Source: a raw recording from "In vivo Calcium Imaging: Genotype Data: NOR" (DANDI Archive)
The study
Male mice of an HIV-1 Tat transgenic line, a model of how this viral protein affects the brain, were imaged with a head-mounted one-photon nVista miniscope in sessions labelled NOR (novel object recognition). The collection was made to compare neuronal calcium activity between Tat(+) mice and Tat(-) controls, without drug treatment.

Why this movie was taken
It is one recording of many, from a Tat(-) control (Animal#4, 104 days old); this excerpt, not chosen for its content, starts about 7 min into the session. Left panel: fluorescence at fixed contrast. Right panel: the same field as dF/F with diffuse background removed, from each pixel's 35th percentile in the clip (black) to only +1.6% (white), so noise is visible. A neuron shows as a bright spot when its calcium rises; vessel and lens edges can flicker with movement. Clip time is 0 to 59.64 s in 200 frames, about 0.3 s apart, each averaging 3 raw frames. Pixels were binned 3x3 and rigid motion corrected; bleaching was not. Brain region, indicator, scale and object-contact times are not given; the picture may be rotated or mirrored.

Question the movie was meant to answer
Which spots in the field, if any, change in calcium signal during this minute, when, and where?

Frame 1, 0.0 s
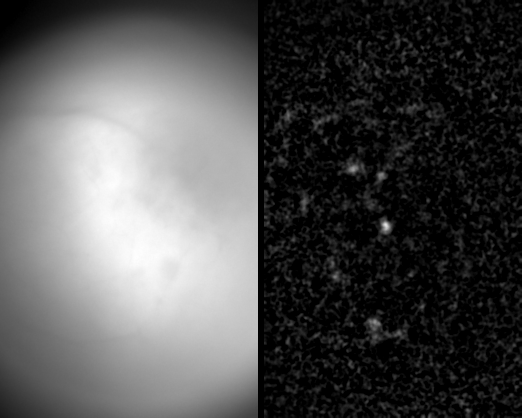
In this freely behaving mouse, neurons carry a fluorescent calcium indicator. When a neuron fires a burst, voltage-gated channels let calcium in and the indicator brightens within a fraction of a second; pumps and buffers then clear the calcium, usually over a second or so, although the indicator itself can slow the decay. The miniscope collects light from a thick slab of tissue, so in the raw view a broad glowing band, probably densely labelled cells and neuropil, hides individual somata, and the darker patches in it may be blood vessels absorbing light. The recording asks which cells are active, and when, in a Tat(-) control, giving the baseline against which Tat-expressing mice can be compared.

At the start, activity is sparse. One compact, probably soma-sized source near the middle of the band stands well above its own low level, so this neuron is probably already in a calcium transient whose onset we missed. Two weaker sources lie on the side toward the curved edge, and another, more diffuse, lies on the opposite side; these could be dimmer, deeper or decaying cells. The fainter streaks near the curved edge could be residual motion. Uncorrected bleaching can also raise early values, so a subsequent fall and new rises would be the better evidence for spiking.

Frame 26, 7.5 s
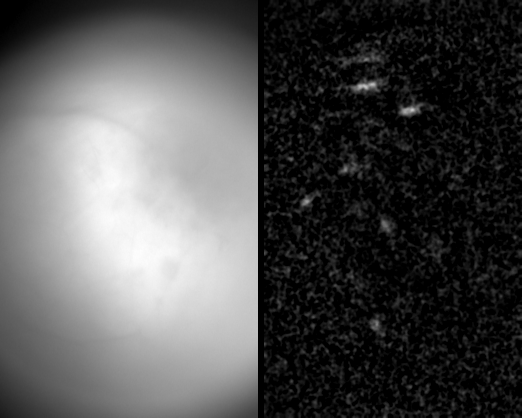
Activity passes from one small set of neurons to another, with no sign of the whole field firing together. The central neuron peaks near 0.6 s and fades over the next 6 s, as expected when spiking wanes and calcium is cleared. It then brightens again to more than half its first peak at 7.2 s, probably a second, smaller burst. The diffuse source beyond it also fades and then partly recovers. The nearest source toward the curved edge was not decaying as I had suggested: it peaks near 1.8 s and stays high to about 3.3 s, while a neighbour touching it and another on its central side light briefly around 2.4–3.3 s.

Around 5 s, two compact spots appear in a row beside that source and have dimmed by 6.3 s. At 6.6 s the touching neighbour flashes to near the display limit and loses about half its signal within 0.6 s. These separate timings favour several cells with brief transients, although a process crossing the plane could also give this row. Between 6 and 7.5 s, a pair of elongated sources brightens beyond the curved edge, one about a second before the other. Off-axis lens aberration could stretch cells this way, but edge motion remains possible.

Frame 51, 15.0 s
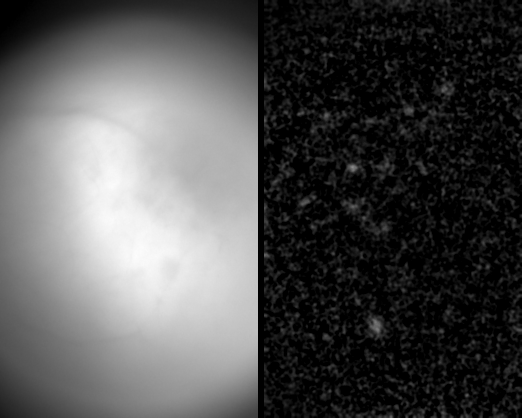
Activity keeps passing among a few sources, and at least three sites now light up again. The elongated pair beyond the curved edge decouples: one fades by 8.7 s while the other is still bright, and both are down to faint traces by 9.9 s. Different time courses favour separate cells over shared motion, though the thin arc along the edge at 9.9 s is probably movement.

A compact source in the band peaks near 8.4 s and declines over about 3 s, while a broader, softer one, perhaps a deeper cell or neuropil, peaks near 9.3 s and lingers to about 11.5 s. Around 11.4 s two neighbouring spots inside the edge rise. The nearer one peaks near 11.7 s and fades first. The other occupies the place of the source that led the first seconds; it peaks near 12.0 s and declines through 15 s, so the same neuron has probably burst again. A spot on the band's outer flank, seen at 7.5 s, rebrightens at 13.8 s in the same place, and the central neuron gives a smaller rise near 12.9 s.

The source at the band's far end stays detectable throughout, strongest near 11.4 s, suggesting repeated or sustained firing. Its persistence argues against bleaching as the main cause.

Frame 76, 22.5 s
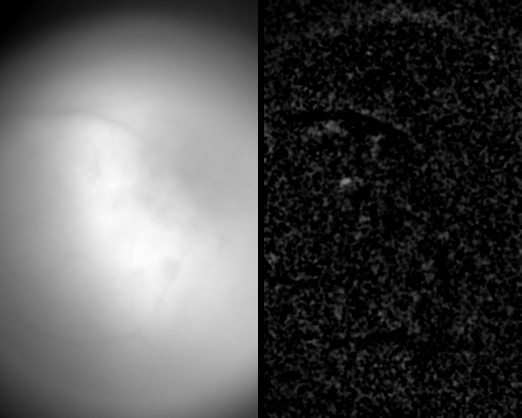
Several neurons become active close together, giving the strongest activity so far. One just inside the curved edge jumps between 17.4 and 17.7 s, exceeds the display range from about 18.0 to 19 s, falls to half its peak in roughly a second and is almost gone by 22.5 s. This fast rise and slower decay fits a spike burst followed by calcium clearance. A source toward the outer flank lights weakly at 16.8 s and more strongly at 18.9 s, and has nearly gone by 20.1 s. A mid-band source peaks near 19.2 s in the place that lit at 8.4 s, so that neuron has probably fired twice, and it remains visible at 21.3 s. Their different decays argue against a shared movement flash, but cannot show whether they share input.

A softer source near the dark patch is brightest around 20–21 s, and another compact cell lights at 21.3 s and is still visible at 22.5 s. The far-end source fades after about 16 s and is lost only by about 20.4 s, so its activity was prolonged but not continuous. The dark arcs now outlining both rims probably reflect movement, making the faint patches near the curved edge unreliable.

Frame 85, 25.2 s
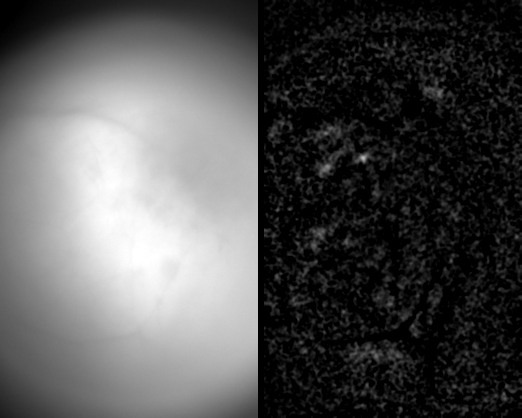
After a brief lull, activity passes to two new sources. The compact cell that lit at 21.3 s does not simply decay: it falls to about half by 23.1 s, partly recovers by 23.4–24.0 s, weakens at 24.3 s and is lost by 24.6 s. A second, smaller bout of spiking would probably explain that recovery better than one brief burst followed by calcium clearance.

Between 24.6 and 25.2 s, a compact source and an elongated neighbour brighten on the side of that cell toward the curved edge. The compact one is probably a soma with fresh calcium entry; the other could be a cell with part of a process, or two blurred sources. Their joint appearance might reflect shared input, but one time point cannot show that.

A small source at the curved edge, clearest at 23.4 s, is gone by 24.0 s, and a softer one beyond it persists from 24.0 s. Broad glows along both rims, beside dark arcs, suggest renewed movement, so these edge signals are less secure.

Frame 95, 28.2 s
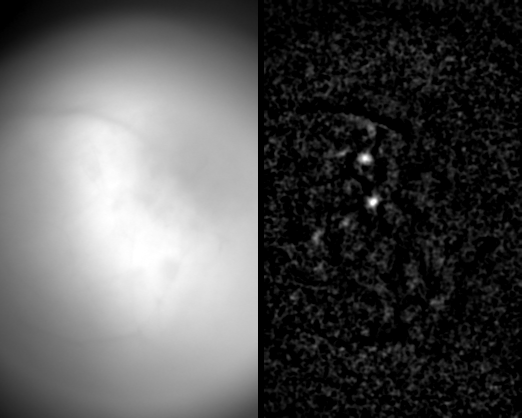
The two sources that came on together now follow separate courses, which weakens the suggestion of a single shared input. The compact neuron keeps brightening from 25.2 s, unevenly, to a peak at 27.9 s and is still strong at 28.2 s. Such a climb probably reflects repeated spikes adding calcium faster than it is cleared, rather than one burst.

Its elongated neighbour resolves into two sources, the second of the readings I offered. The broader part peaks near 25.5 s and then fades, while a compact spot at its other end peaks around 26.4 s and has lost more than half its signal by 28.2 s. They are probably two cells, although a soma and its process could also differ in timing.

Deeper into the band, another neuron stays faint from 26.1 s, jumps between 27.3 and 27.6 s and also peaks at 27.9 s, probably weak firing followed by a stronger burst. A softer source farther along the band, toward its outer flank, and a small companion are brightest near 26.4 s and then dim. The fresh bright arc along the curved edge at 28.2 s is probably movement.

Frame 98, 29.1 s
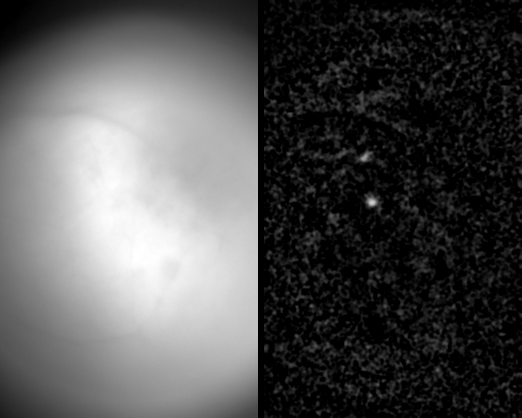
Both bright neurons are now passing from calcium entry to clearance, with no new source joining them. The compact neuron nearer the curved edge is already falling at 28.5 s and has lost much of its signal by 28.8 s, leaving a weak, slightly elongated spot at 29.1 s. After its long climb, this probably means that spiking has slowed or stopped, so pumps and buffers outpace entry.

The neuron deeper in the band, which jumped later, stays near its peak through 28.5 s, is still strong at 28.8 s and dims clearly only by 29.1 s. This lag fits its later burst, although different clearance rates could contribute. The softer source farther into the band sinks almost into the noise.

The bright arc along the curved edge disappears by 28.8 s while both neurons persist, supporting the movement reading. Because the first neuron's sharpest drop coincides with that change, movement may exaggerate its speed.

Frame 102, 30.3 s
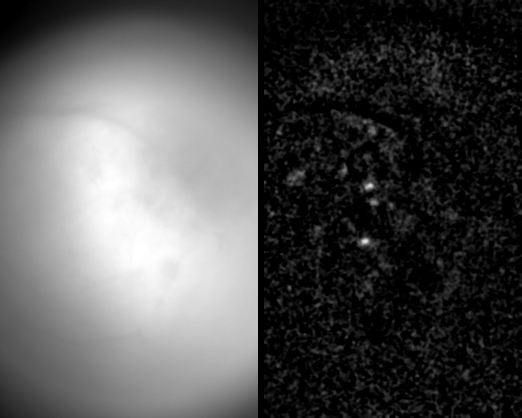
Activity passes to two more neurons as the previous pair finishes clearing calcium. The neuron nearer the curved edge fades into the noise by 30.0 s. The deeper one declines more gradually and is only a weak spot at 30.3 s, so its drop continues after the earlier edge flash has gone, as expected of calcium clearance.

Farther into the band, a third neuron is faint at 29.7 s, bright by 30.0 s and still strong at 30.3 s. This steep rise is probably a spike burst. A fourth, between the two fading cells, emerges from a diffuse haze at 30.0 s into a compact bright source at 30.3 s. The fading neuron beside it keeps its place, so this is a separate source rather than a displaced image of the same cell. The fourth lies where a source lit briefly near 2.7 s, so it is probably the same neuron returning. The site that flashed at 6.6 s gives only a faint blip at 30.0–30.3 s.

A soft patch on the outer flank also strengthens from 30.0 s, perhaps a deeper cell. The curved edge is outlined again, probably by movement, so the weak spot there is doubtful.

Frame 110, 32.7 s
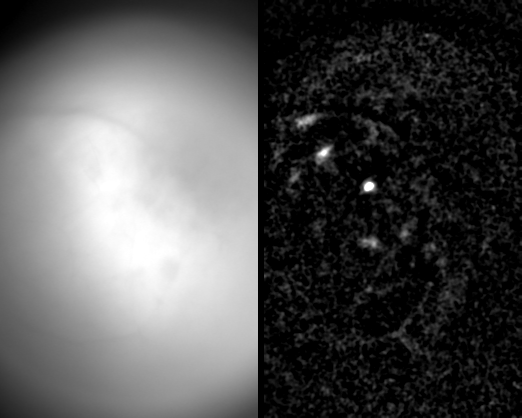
The fourth neuron, which had only just emerged at 30.3 s, now dominates: it keeps brightening through 31.2 s and stays in place, at or near the top of the display range, to 32.7 s. Sustained spiking probably keeps calcium entry matched to or ahead of clearance, though clipping hides whether the signal still climbs or has begun to fall. The older fading cell beside it is lost by 31.2 s.

The third neuron drops sharply by 30.6 s, but its site does not go dark. From 31.5 s it carries a dimmer, broader signal extending to one side, perhaps from an adjoining cell or process joining its residual calcium.

Toward the outer flank, a neuron emerges from faint haze at 31.8 s, is compact by 32.4 s and bright at 32.7 s, so a burst is probably under way. An elongated source at the curved edge rises with it; movement could contribute there, as in the branching line at the opposite rim. The soft flank patch noted earlier weakens, so the flank is not brightening as a whole.

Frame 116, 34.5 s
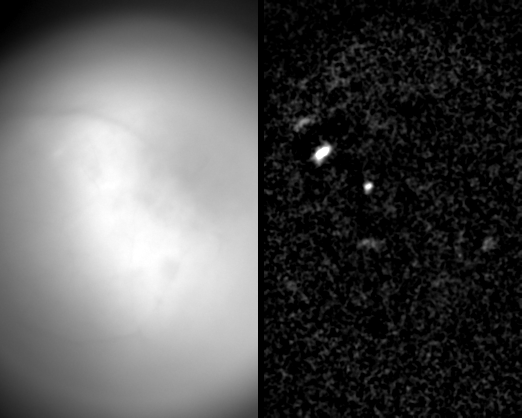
The lead passes from the fourth neuron to the one toward the outer flank, whose burst is confirmed. The flank neuron brightens and broadens steadily after 32.7 s until its core exceeds the display range, and it is still clipped at 34.5 s. Repeated spiking is probably still adding calcium at least as fast as it is cleared. Its elongated outline could be a soma with a stretch of dendrite, or off-axis blur.

The fourth neuron has now passed its plateau: its bright core shrinks from 33.0 s and is smaller and dimmer, though still strong, at 34.5 s. This slow fall suggests that firing is tapering rather than stopping abruptly.

The elongated curved-edge source fades after about 33.6 s while the flank neuron climbs, so they do not share one signal. It was already bright before the thin edge arc peaked at 33.6–33.9 s, and it outlasts the arc, which favours some real activity alongside movement. The third neuron's site only dims slowly.

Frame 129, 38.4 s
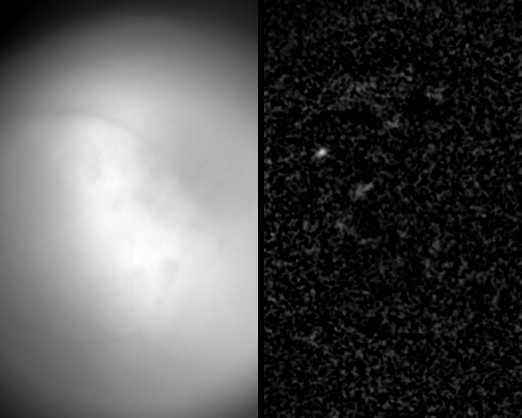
The neurons that led the last few seconds now mostly clear their calcium, and no new cell takes over by 38.4 s. The flank neuron is already dimming from 34.8 s in the fluorescence panel, though it stays clipped to about 35.7 s, and then shrinks to a modest compact spot.

Between it and the fourth neuron, a cell absent at 34.5 s rises by 34.8 s, peaks at 35.1 s, has lost more than half its signal by 35.7 s and is barely traceable by 36.6 s. It occupies the place that flashed at 6.6 s with an equally quick fall. This is probably one neuron's brief burst, and the repeatable speed may reflect that cell's own calcium handling, so the flank neuron's longer decline need not mean tapering spikes alone. The third neuron's site also jumps at 34.8 s, as strongly as at 30.0 s, and the fourth brightens slightly. Shared input is possible; the much smaller rise in the fourth could also come from a slight focus change.

The fourth neuron holds its signal through 35.7 s, then dims. By 36.9–37.2 s a second spot appears immediately beside it, and both fade to a faint smear by 38.4 s. An adjoining cell is likely, though a process of the same neuron could look similar.

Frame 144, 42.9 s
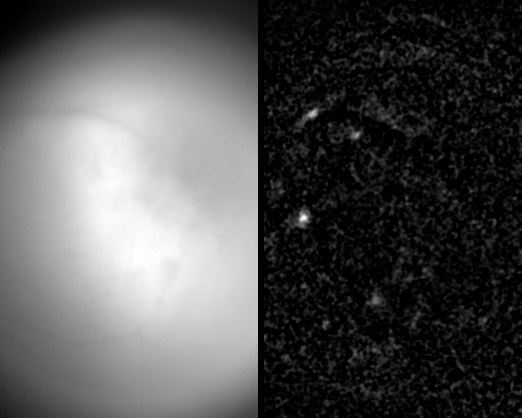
The third neuron fires another brief burst, a lull follows, and then another cell takes the lead. Its mid-band site is almost dark at 38.4 s, near or above the display limit by 39.0 s, clearly dimmer at 39.9 s and barely traceable by 41.1 s, as expected when calcium enters quickly and is cleared over a second or two. With its rises at 30.0 and 34.8 s, this makes three bursts in about 9 s. The flank neuron loses its remaining signal by 41.4 s, completing its long decline.

The fourth neuron's smear becomes a thin, forked line at 39.0–39.9 s. This could be dendrites, but a moving vessel edge seems as likely, because the curved edge is outlined then too.

Few sources stand out at 41.4–42.0 s. A neuron on the band's outer side is faint at 42.0 s and bright by 42.9 s, probably a fresh burst; its soft halo may be scattered light or nearby processes. A dimmer source appears deeper in the band. Two spots by the curved edge also brighten. The inner one peaks near 42.6 s where a spot lit at 11.7 s, which favours a real cell, but the dark arc beside them keeps movement a serious alternative.

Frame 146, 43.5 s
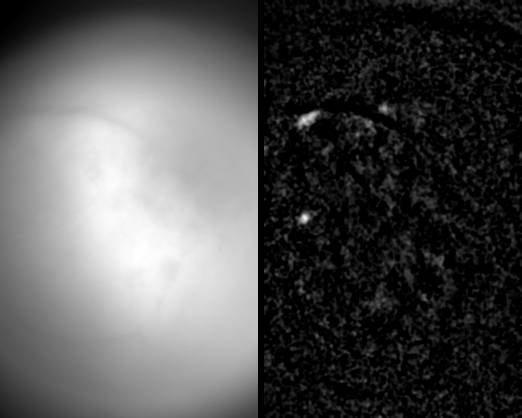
The outer-side neuron has stopped brightening and is probably beginning to clear calcium. It holds its place and keeps a bright core through 43.5 s, but the soft halo noted at 42.9 s contracts around it. Light from nearby processes may be falling faster than the soma's own signal, though a slight focus change would also sharpen the spot. The dimmer cell deeper in the band sinks to a diffuse trace, so neither looks like the start of a wider burst.

At the curved edge, the two earlier spots part company. The inner one is lost by 43.2 s, while the elongated source strengthens and broadens, and a new spot appears just beyond the edge at 43.5 s. Different courses allow for real firing in the elongated source, whose signal is concentrated on one stretch. However, the dark arc deepens alongside it and another darkens near the field's margin, so movement probably contributes, and the new spot is especially doubtful.

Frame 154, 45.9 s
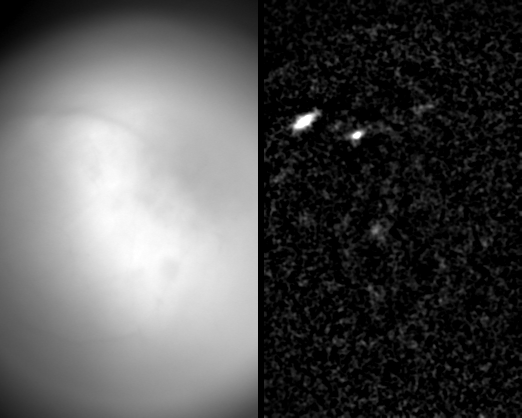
The elongated source at the curved edge now looks like a neuron in sustained firing. It brightens steadily from 43.5 s, exceeds the display range by about 44.7 s and stays clipped to 45.9 s. Over the same time the dark arc beside it fades almost away, so movement, which I had treated as a likely contributor, cannot explain most of this signal. In the fluorescence panel it is still climbing to about 45.9 s, when it stands about 2.5% above its baseline, so repeated spikes probably keep calcium entry ahead of clearance. The spot just beyond the edge fades by about 44.4 s, in keeping with the doubt about it.

The outer-side neuron goes on clearing calcium: it dims at 43.8 s and is only a weak trace from 44.4 s.

Just inside the curved edge, the inner spot seen at 42.6–42.9 s returns in the same place: faint within a haze at 45.0 s, compact and bright by 45.6 s, and brighter still at 45.9 s. This is probably a new and stronger burst of one neuron. A softer mid-band source, perhaps a deeper cell, appears by 45.3–45.6 s. The staggered onsets give little support for one shared trigger.

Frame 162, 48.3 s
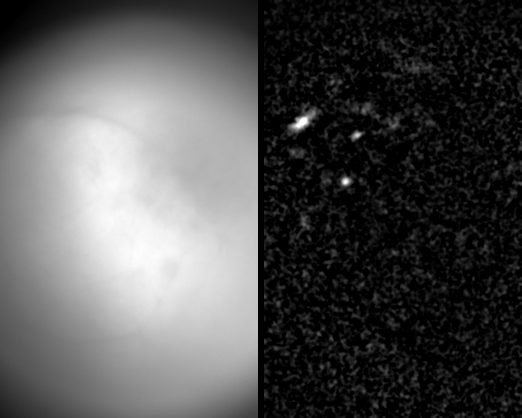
The two neurons near the curved edge move from calcium entry towards clearance, at different rates, while activity starts deeper in the band. The neuron just inside the edge peaks near 46.5 s, is falling by 47.1 s and has lost more than half its rise by 48.3 s, as expected once its burst ends or slows. The elongated one holds its plateau to about 46.8 s and then starts to dim, though it stays clipped through 47.4 s and keeps a bright core at 48.3 s, so its spiking probably tapers rather than stops. Movement outlines both rims around 47.1–47.4 s, but the two neurons hold their places.

The softer mid-band source disappears by about 47.1 s. At 47.4 s a spot appears inside the band and is fading by 48.0 s, as a separate spot beside it lights and brightens to 48.3 s in the place of the cell active at 21–24 s. These are probably two neighbouring cells firing in sequence, although processes of one cell cannot be excluded. A faint, diffuse patch toward the outer flank from 47.1 s lies at or close to the outer-side neuron's site, so it may be a weak return of that cell.

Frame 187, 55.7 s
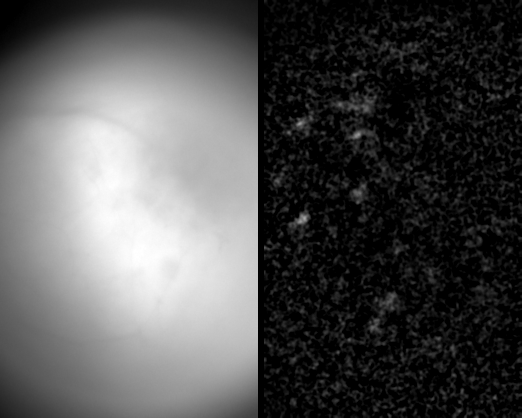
The neuron just inside the curved edge fires again. Its declining signal reaches a minimum near 50.3 s, climbs to a second peak around 51.5 s and falls to about a third of that by 55.7 s. A neighbour beside it jumps at 49.5–49.8 s, peaks near 50.0 s and has halved by 51.2 s, before the first cell's second peak. It occupies the place of the neuron that flared at 18 s, so that cell has probably burst twice. Their different courses favour two cells.

Deeper in, the sequence among neighbours takes another step: as the cell bright at 48.3 s fades, the site beside it, which flashed at 6.6 and 35.1 s, lights at 48.6 s and is nearly gone by 49.5 s. The mid-band neuron of 8.4 and 19.2 s brightens a third time, peaking near 50.3 s. Beyond the edge, a soft elongated source peaks near 50.6 s and lingers to about 54.5 s.

The elongated neuron declines over several seconds, consistent with tapering spikes, although edge movement probably contributes to its later thin remnant. The outer-side neuron of 42.9 s fires a second burst, faint at 53.3 s, brightest at 54.5 s and about half as bright by 55.7 s. Only weak, diffuse sources accompany it then, including two toward the band's far end, so activity is near a lull.

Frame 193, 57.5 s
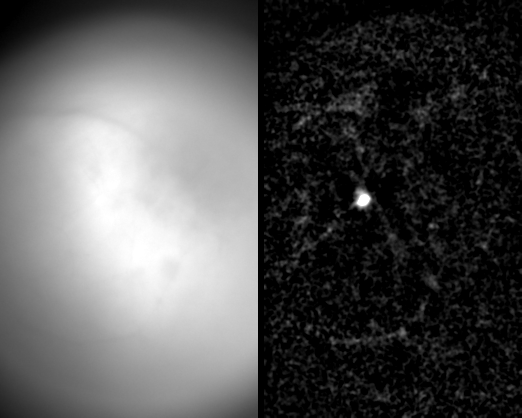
The lull ends as one mid-band neuron fires strongly, probably a sustained train of spikes. Only a soft haze marks its neighbourhood at 55.7 s. A compact core begins to show at 56.0–56.3 s, exceeds the display range by 56.6 s and is still clipped and broader at 57.5 s, so calcium entry is probably keeping pace with or outrunning clearance. The haze sat slightly toward the curved edge from that core, where a dimmer lobe shows again at 57.5 s. It lies where the small spot beside the fourth neuron lit at 37.2 s, without this core, which favours an adjoining cell over a proximal dendrite.

Faint lines converge on the soma by 57.5 s and could be dendrites carrying calcium. However, one was already visible at 56.6 s without clearly tracking the soma's rise, and a thin arc appears along the opposite rim from 56.9 s, so shifting vessel edges are at least as likely.

The outer-flank neuron sinks to a trace by about 57.2 s, and the two far-end sources are lost by about 57 s, so this is one cell's burst, not a general rise.

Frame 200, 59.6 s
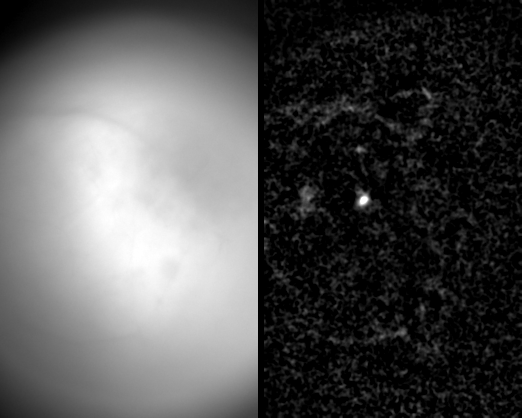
The mid-band neuron holds its plateau and then begins to clear calcium. The clipped area contracts from 57.8 s, but the fluorescence panel stays near its highest level to about 58.7 s and falls by roughly a quarter by 59.6 s. Spiking is probably tapering; the clip ends before its return to baseline. The dimmer lobe shrinks early, and the faint lines largely fade by 58.7 s while the soma stays bright. Dendrites can clear calcium faster than somata, but this mismatch and the still-outlined rims keep vessel movement a strong alternative.

On the band's outer flank, a soft patch strengthens from 58.7 s around the site that lit repeatedly in the first 15 s, perhaps the same cell or neuropil near it. A weak spot toward the curved edge is clearest at 59.6 s, too late to call a transient. Beyond that edge, a small spot gives way to a hooked line by 59.6 s, so it is probably movement.

Across this minute, activity passed among scattered neurons without a field-wide event, and about a dozen sites lit more than once. Without object-contact times, these bursts cannot be tied to exploration.

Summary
Neurons in this freely behaving mouse report spiking through a calcium indicator: calcium enters quickly during bursts and is cleared more slowly, so each active cell brightens and then fades. Activity was sparse and passed among scattered cells, many of which returned: about a dozen sites lit more than once in the minute. A central neuron, already bright at 0 s, faded over several seconds and rose again, more weakly, near 7.2 and 12.9 s. Several neurons brightened close together around 17–21 s, and two more peaked together at 27.9 s.

A longer sequence followed. One neuron rose at 30.3 s and stayed near the display limit to about 33.5 s, and a flank neuron peaked at about 34.5 s. A third, mid-band neuron burst at 30.0, 34.8 and 39.0 s. An elongated source at the curved edge peaked at about 45.9 s, joined by a neuron just inside the edge that peaked near 46.5 and 51.5 s. An outer-side neuron burst at 42.9 and again at 54.5 s. After a lull near 55.7 s, a mid-band neuron stayed strongly active from 56.3 s and was still bright at the end. The field never brightened as a whole.

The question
The movie answers this partly. Roughly 35 spots change, mostly within the bright band and along its curved edge, by only about 1–4% of local fluorescence. The clearest are compact, rise and fall in place, and are well separated from moving edges: the central neuron (0 s), the flank and fourth neurons (34.5 s), the neuron inside the curved edge (46.5 s) and the mid-band neuron (56.3–59.6 s). Sites that light again in the same place are also strong candidates: mid-band at 8.4, 19.2 and 50.3 s; inside the edge at 18.3 and 50.0 s; the outer side at 42.9 and 54.5 s. The elongated edge source at 45.9 s is convincing too, because it stayed bright while the neighbouring dark arc faded. Rim arcs (25.2 s, 59.6 s) and the hooked line at 59.6 s are probably movement. Soft patches remain uncertain, and clipping flattens the largest peaks in the dF/F view. Bleaching is unlikely to matter much, since overall fluorescence does not fall across the minute. Contact times, more animals and matched Tat(+) recordings would be needed to link activity to behaviour or genotype.

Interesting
1. Transients differ in duration, and some sites repeat their own pace. The cell beside the flank neuron lost about half its signal within roughly 0.6 s at 6.6 and 35.1 s; the neuron inside the edge that flared at 18.3 and 50.0 s took about 1.1 s both times; the elongated edge neuron took about 4 s after 45.9 s. Repeated fast decays hint at cell-specific buffering or clearance, while the slow ones could be longer spike trains. Confidence in the difference is high, in its cause low. Unclipped traces with spike inference, cell-type-specific labelling and simultaneous electrophysiology would separate these.

2. The curved-edge source occupies nearly the same place around 33 s and at 45.9 s, when it is about twice as bright. One neuron may have fired weakly and then strongly, perhaps as its input or excitability changed. I am moderately confident that it is one cell, less so about the earlier signal, given edge movement. Footprint matching, motion regressors and behavioural timing would test this.

3. Adjacent spots sometimes lit in sequence (5.1–6.6 s, 25–28 s and 47.4–48.6 s), the first and last ending at the same site. That site and the third neuron also rose together at about 30.0 and 34.8 s. This might indicate local connections or shared input. Confidence is low, since with so many pairs chance could produce it, and processes of one cell could explain the rows. Source demixing, time-shuffled controls over the whole session and two-photon imaging would help.

